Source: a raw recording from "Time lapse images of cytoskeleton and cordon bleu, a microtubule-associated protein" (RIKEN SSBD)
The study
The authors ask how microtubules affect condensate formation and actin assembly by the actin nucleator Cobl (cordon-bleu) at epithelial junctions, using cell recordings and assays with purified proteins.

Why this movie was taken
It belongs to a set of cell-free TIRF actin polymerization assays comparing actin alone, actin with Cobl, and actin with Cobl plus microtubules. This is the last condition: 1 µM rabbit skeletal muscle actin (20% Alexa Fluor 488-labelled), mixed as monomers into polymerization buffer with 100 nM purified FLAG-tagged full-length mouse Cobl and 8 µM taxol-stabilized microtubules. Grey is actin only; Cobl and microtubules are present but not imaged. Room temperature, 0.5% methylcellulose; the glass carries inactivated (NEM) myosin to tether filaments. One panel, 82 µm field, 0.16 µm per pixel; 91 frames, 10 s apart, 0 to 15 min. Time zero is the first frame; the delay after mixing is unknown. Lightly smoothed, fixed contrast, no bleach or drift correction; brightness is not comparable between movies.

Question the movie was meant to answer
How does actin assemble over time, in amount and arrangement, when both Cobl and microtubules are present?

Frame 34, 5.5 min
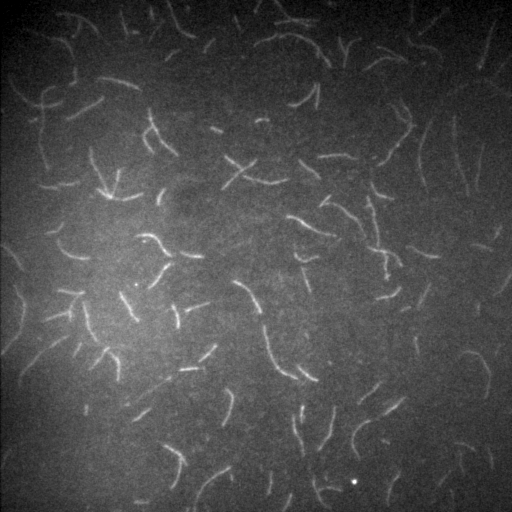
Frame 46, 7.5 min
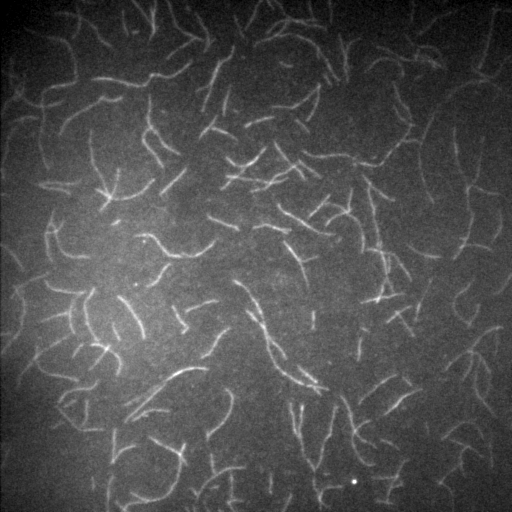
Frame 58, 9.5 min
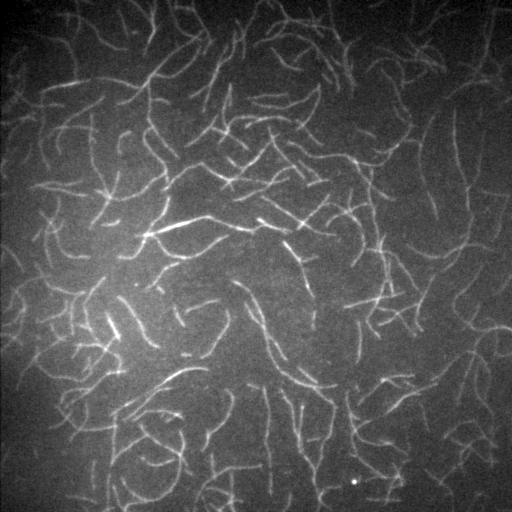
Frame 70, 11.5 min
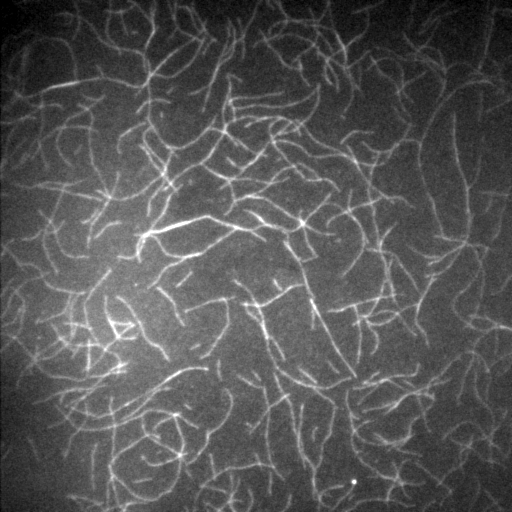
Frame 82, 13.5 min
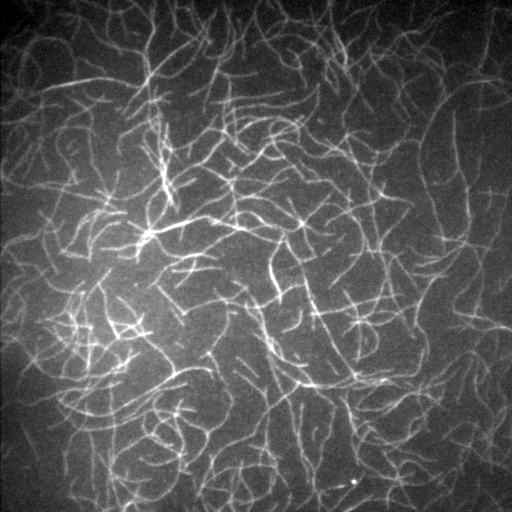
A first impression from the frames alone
A punctum on a filament side is followed by parallel growth and then by a fan of new strands. A bright spot appears near one end of a short filament at about 8.0 min. A doubled stretch then spreads along it at about the free barbed-end rate until about 9.5 min, and from about 9.8 min three strands fan out and lengthen with their growing ends pointing away. Two events starting on one short filament suggest local nucleation or tethering on the filament side, as might come from Cobl bound there. A capture event followed by ordinary growth is the main alternative. This is the best candidate in the movie for locally nucleated rather than captured actin.

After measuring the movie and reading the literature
Actin fan probably built from captured, growing filaments
In one event in one movie, a small actin fan that looked like new filaments sprouting from an older one is better explained by a drifting short filament sticking to it and already growing filaments passing its end; actin alone, without Cobl or microtubules, forms similar doublets and forks.

Two limits come first. Cobl and microtubules are not imaged, so side nucleation cannot be ruled out. No strand tips are visible at frames 55-60, so the fan's origin is inferred. Everything below concerns one event.

Seen: a short actin filament grows from a fixed pointed end, its barbed end moving to the upper left at 1.55 um/min. At 7.8-8.0 min a bright object appears at this growing tip. The doubled stretch that follows carries about twice the single-filament signal. Its upper edge stays nearly fixed while its lower edge runs toward the mother's pointed end at 1.3-1.55 um/min. The second filament is antiparallel and grows at the free-end rate.

How it began: in frame 48 a loose filament about 1.6 um long is seen 2.6 um away. In frame 49 it is gone, and an object of similar length and signal sits on the mother's tip, a jump at least five times the neighbouring steps. That this is one filament is inferred. Across the movie, 9 of 48 such transients are followed by a settled neighbour of similar length (0.9 expected by chance), and 11 of 87 in two actin-alone movies (1.4 expected), so drifting filaments settle without Cobl. Against this, a small spot is already on the mother in frame 48 while the loose filament is still apart, so a seed already present remains possible.

The fan: strands B and C begin at the mother's pointed end, where the antiparallel filament had arrived at about frame 57 and another filament at frames 54-55. C's back-extrapolated start is frame 57.6, and the antiparallel front's line predicts its tip within 1.5 px. B's start, 54.9, also fits, but the other filament's extrapolation misses B by 3-4.5 px. Strand A is first seen about 1.6 um long, either captured or swinging into focus.

The controls: in 2 of 2 actin-alone movies opened, filaments several micrometres long join residents between frames and make doublets, forks and crosses. In the one Cobl-only movie a bright bundle lands whole and gathers side strands. A rough count of on-filament gains was higher in three Cobl+MT movies (38-52) than in actin alone (15, 29) or Cobl alone (13), but density and crossings confound it. It leaves room for some help from Cobl with microtubules, not for a claim of side nucleation.

Known: methylcellulose above about 0.2% bundles actin unaided (PMC2443286), and this assay has 0.5%. Filaments meeting at shallow angles can pair antiparallel (PMC4446331). Crowding as the cause here was not tested. The source paper's text was unavailable.

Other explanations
Local nucleation at or near the mother's tip by bound Cobl, about 12%. For: near-diffraction-limited spot in frame 48 before the jump, three strands near one filament, strand A with no known parent. Against: the one-step jump in signal, the matching drifting filament, B and C rooted at the mother's pointed end where two ends had arrived, and similar structures in actin alone. Untestable without fluorescent Cobl.

Attachment or bundling by Cobl or an unseen microtubule rather than polymer crowding, about 7% as the main cause. For: on-filament gains per 10^4 um.frame are 38, 52 and 43 in three Cobl+MT movies against 15 and 29 in actin alone. Against: Cobl alone gives 13; movies were sampled over different frames; filament density, crossings and edge noise confound the count. Crowding as the cause of alignment is itself inferred from the literature, not tested here.

Imaging artefact, about 3%. No projection or averaging over planes is described; light smoothing lengthens objects slightly but cannot make a one-frame object or reverse a growth direction. The thin focal layer and 10 s interval could make a filament swinging into focus look as if it appeared at finite length; this applies most to strand A.

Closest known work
Nearest opened: PMC2443286 (passages), Köhler et al. 2008. Methylcellulose above about 0.2% reorganises F-actin into bundles without bundling proteins, and the authors warn about biochemical assays in it. Same: a crowding agent at a bundling concentration (0.5% here). Differs: bulk 9.5 uM actin, not single filaments watched while growing. Left as new: only this one worked example, no new mechanism.

PMC4446331 (passages): filaments meeting at shallow angles grow past each other as antiparallel structures, and at larger angles bend into parallel ones. Same: contact geometry gives antiparallel pairs. Differs: patterned nucleation and simulation.

PMC4559358 (abstract only): Cobl nucleates actin through three WH2 domains; the abstract does not mention side nucleation.

PMC3762362 (abstract only): Arp2/3 daughter branches on mother filaments, true side nucleation, but Arp2/3 is not listed in this assay.

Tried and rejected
The angular-sector tracker returned zeros for the lower-left filament (edge bug); two later versions tracked it only to about frame 50, so its arrival rests on the images.

The first on-filament detector missed the focus event and gave mixed results. The second found it but scored it as beyond the mother's mask, so it is not in the on-filament count; those rates are a rough guide only.

A loose whole-field count of one-frame filaments returned thousands, mostly noise. Stricter counts gave 39 and, with a slightly shorter length limit, 48 in the main movie.

The idea that strand A peeled out of a three-filament bundle could not be tested because of saturation. The first version of this report said capture explained the punctum fully; the frame-48 spot measured in a check speaks against that, and the probability was lowered.

